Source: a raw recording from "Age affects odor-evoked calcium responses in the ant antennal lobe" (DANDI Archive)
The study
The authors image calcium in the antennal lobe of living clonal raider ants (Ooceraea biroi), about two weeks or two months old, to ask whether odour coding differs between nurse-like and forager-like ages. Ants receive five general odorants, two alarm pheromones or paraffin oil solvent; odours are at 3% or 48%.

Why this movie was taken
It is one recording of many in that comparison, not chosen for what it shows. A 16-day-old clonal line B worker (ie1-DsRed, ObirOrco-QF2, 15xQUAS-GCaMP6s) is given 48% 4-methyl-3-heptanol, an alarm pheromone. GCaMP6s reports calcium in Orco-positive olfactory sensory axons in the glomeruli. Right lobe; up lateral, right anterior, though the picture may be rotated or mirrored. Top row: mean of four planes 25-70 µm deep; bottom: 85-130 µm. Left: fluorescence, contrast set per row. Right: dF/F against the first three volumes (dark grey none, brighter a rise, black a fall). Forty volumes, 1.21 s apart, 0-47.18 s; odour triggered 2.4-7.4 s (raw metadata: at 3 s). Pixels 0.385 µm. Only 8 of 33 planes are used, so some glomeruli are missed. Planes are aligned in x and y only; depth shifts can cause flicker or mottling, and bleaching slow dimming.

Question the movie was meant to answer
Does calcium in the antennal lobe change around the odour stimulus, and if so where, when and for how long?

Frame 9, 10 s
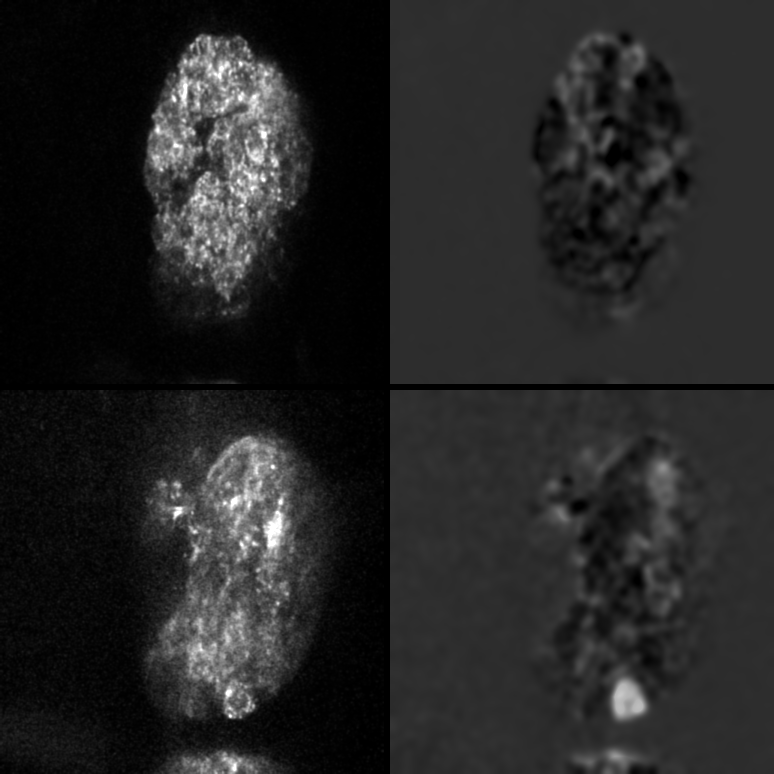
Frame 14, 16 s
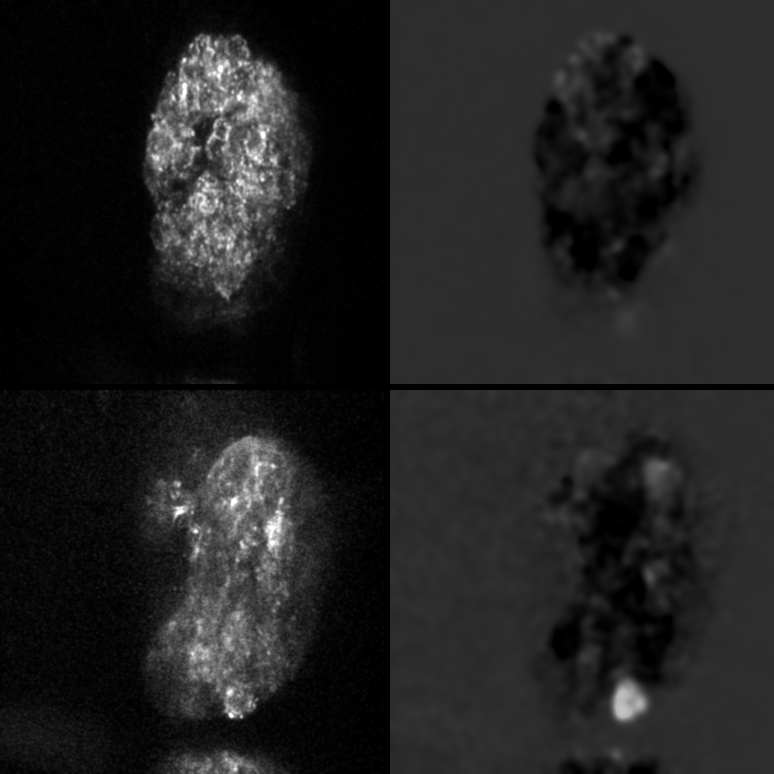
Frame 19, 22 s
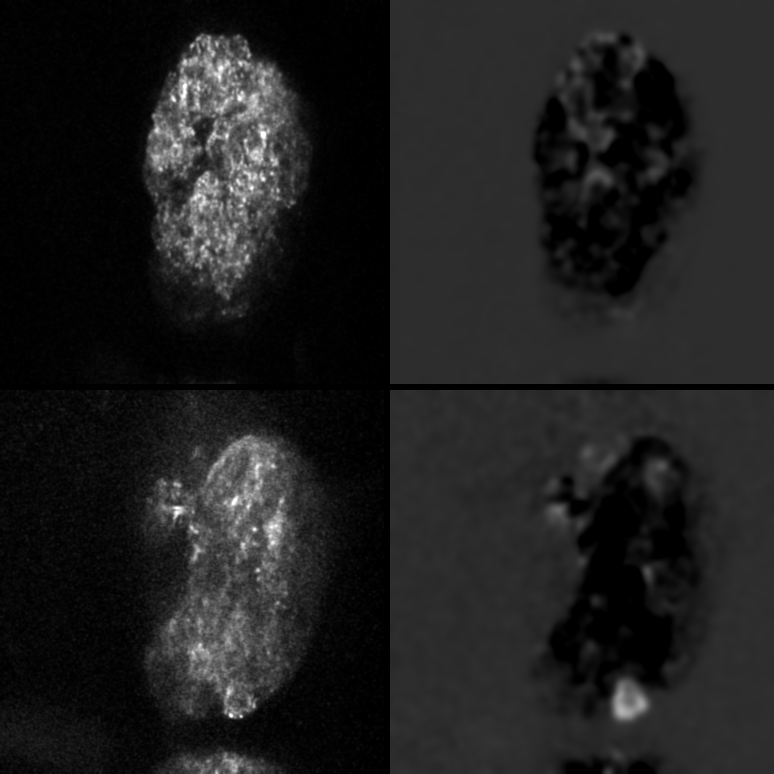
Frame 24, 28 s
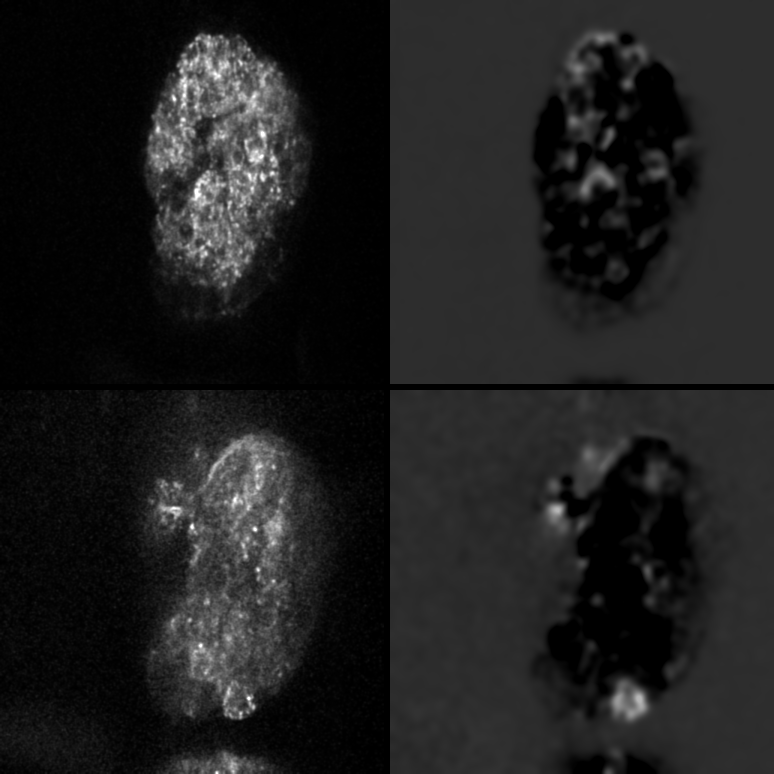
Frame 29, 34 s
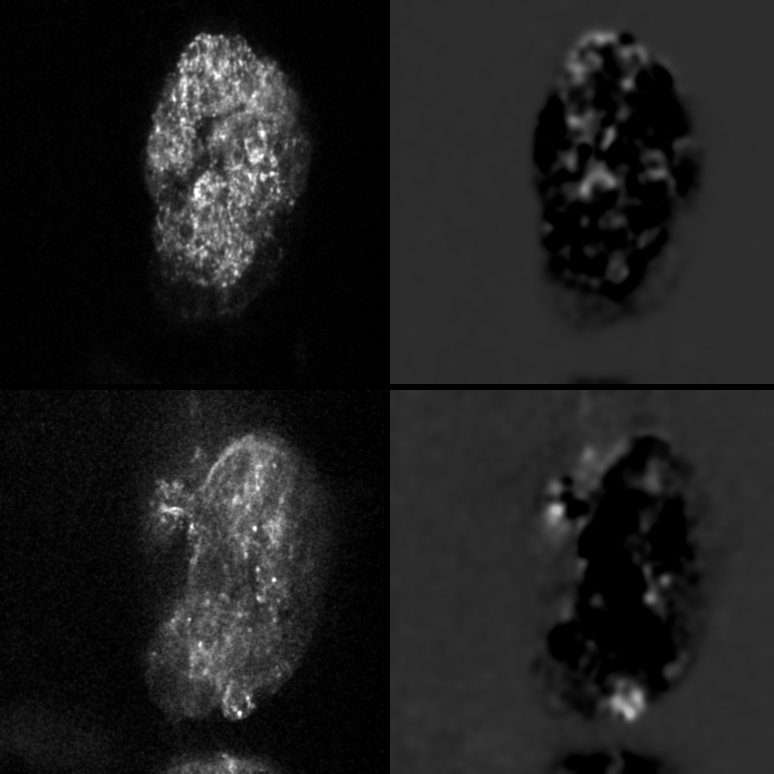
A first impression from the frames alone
Sensory-axon calcium outlasts a roughly 5 s alarm-pheromone pulse by about 40 s. Seen: dF/F in one glomerulus is absent at 6 s, clear at 7 s, near 80% at 12-13 s, 40-47% through 22-28 s and still positive at 47 s, while the surrounding deep neuropil falls below baseline. Known: GCaMP6s decay takes a second or two, so the indicator alone cannot hold this signal. Inference: receptor neurons keep firing, pheromone lingers in the sensilla or airstream, or terminals clear calcium slowly. The opposing dimming means dF/F probably understates the persistence. A long afterresponse in the sensory input itself could hold an alarm state beyond the odour pulse. The notes report a larger response in this ant's other trial that almost recovered by 47 s, so the duration is variable and may depend on recent exposure.

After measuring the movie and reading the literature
Alarm-odour calcium signal outlasts odour puff
In two of three ants, nerve endings that detect an alarm scent stayed bright for tens of seconds after a five-second puff, but nobody measured how long the scent lingered and similar slow signals are known in flies, so this is not evidence of an alarm memory.

What was not tested comes first: no odour trace, sensillum recording or 3D-registered plane was available, so the cause of the persistence is unknown.

What is seen is a small glomerulus at the medial edge of the antennal lobe whose calcium outlasts a nominal five-second pulse of 4-methyl-3-heptanol. Fluorescence was at baseline at 6 s, up 37% at 7.3 s, peaked at 129% at 12.1 s and fell to half at 29 s. None of 152 equal-sized patches exceeded 28% at the peak or 26% at 25 s.

The end of the tail is weak. Tissue texture changed strongly. By 47 s the left half was at baseline and bright puncta on the right kept the mean at 28%. A small patch elsewhere reached 121% late. Averaging four planes, aligned only sideways, could produce this last part. It is unlikely to produce the odour-timed rise, which recurred with the same region in the ant's second trial.

Slow decay appeared in three of four movies with this odour, from two of three ants. Traces from the second trial and second ant halved at 22-30 s and fell below 10% at 34-47 s. The third ant showed no clear response, only fluctuating spots. In paraffin oil, regions of glomerular size stayed low, but selected single points rose by 60-85% around 7 s, one lasting to the end. These count against trusting small, isolated signals.

With ethylpyrazine the focal glomerulus was silent after the odour, while four of four responding regions kept 58-102% of their peak. Drift was not checked there, so one trial argues against, but does not disprove, an alarm-specific tail.

The indicator's one-to-two-second decay cannot explain the signal. Late onset, a peak after nominal offset and a 48% source fit lingering odour. Neuronal persistence is also possible: the nearest paper opened, PMC3226658, reports about 40-90 s responses of fly sensory-axon terminals to five-second odours, and one fly receptor's neurons fire for minutes after certain odorants.

The captions indicate that the source paper plots alarm-odour time courses, and its measure sums them to the last volume; its peak window follows odour offset. It remarks on slow decline only for 3-hexanone, and its figures could not be viewed. What remains new is the ant, the odour and the single glomerulus. I judge it a new example of a known phenomenon, not evidence for a stored alarm state.

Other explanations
1. Lingering odorant as main cause: about 45%. For: late onset, peak after nominal offset, 48% source. Against: no direct measurement; ethylpyrazine ROIs differ in one trial.
2. Sustained receptor firing or slow terminal clearance as main cause: about 35%. For: fly precedents. Against: no electrophysiology or odour trace. 1 and 2 form the best-explanation family.
3. Depth shift or motion makes the whole persistence: about 8%. For: texture loss, slow single points in paraffin, 140 px patch at +121%. Against: whole-glomerulus rise outside 152 of 152 discs to 25 s and repeated with the unchanged ROI. For the last 10 s of the main movie a contribution is likely, about 65%.
4. Special alarm-pheromone after-response holding an alarm state: about 6%. Against: four of four ethylpyrazine ROIs in the same ant last longer (one movie, drift untested); no behaviour recorded.
5. Indicator kinetics alone: under 5%. GCaMP6s decay of 1-2 s is far shorter (established knowledge), though saturation can lengthen it.
6. Bleaching: excluded as cause, since it lowers fluorescence and the uncorrected trace persists.

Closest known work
Nearest: PMC3226658 (passages opened). Drosophila sensory-axon terminals, 5 s odour, GFP-aequorin: first-application durations about 67 s spearmint, 40 s citronella, 90 s octanol; second component attributed to intracellular stores. Same: compartment, stimulus length, time scale. Differs: fly, general odours, reporter. Left as new: only the species, odour and single-glomerulus view.
PMC5960692 (passages opened): Drosophila ORN axons, 10 s odour checked by photoionisation detector; median 27% of responses 'prolonged', but in most glomeruli positive responses were back to baseline within the 20 s recording.
PMC4735300 (passages opened): ab1A/Or42b neurons fire for minutes after 0.5 s of particular odorants. It cites pyrazine cases (Montague 2011, PMC3116233, not in the collection).
PMC4994068 (passages opened): intense odour prolongs peripheral firing for seconds; GABA receptors sharpen terminal voltage.
PMC11265976 (source, opened): same dataset; time courses plotted, this tail not discussed.
PMC9941220 (passages opened): attraction to 4-methyl-3-heptanol persists beyond the first minute with the source present; not a neural result.

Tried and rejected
Rejected: bleaching and duplicate frames; depth shift as cause of the whole response (152-disc null; unchanged ROI in second trial). Not accepted: lobe-normalised tau 63-76 s. My earlier statement that the paraffin movie held no comparable compact response is narrowed: true for thresholded ROIs and equal discs, not for selected single points. My earlier rejection of pheromone specificity is narrowed to 'argued against by one ethylpyrazine trial', because drift at those ROIs was not tested.
Facing strip: +169% at 12.1 s in the same ant's other trial, but flanking strip regions also rose to +52%; in the main movie the strip shows no separable response and falls. Its identity as the other lobe is inferred.
The 'larger response in the other trial' holds for raw gain (about 302 versus 222 decoded units), not for dF/F in the same ROI (108% versus 129%). Trial order not testable. Nominal odour time differs between caption (2.4-7.4 s) and raw metadata (3 s). No open copy of the 2023 ant paper; searches 26 and 28 found nothing closer.

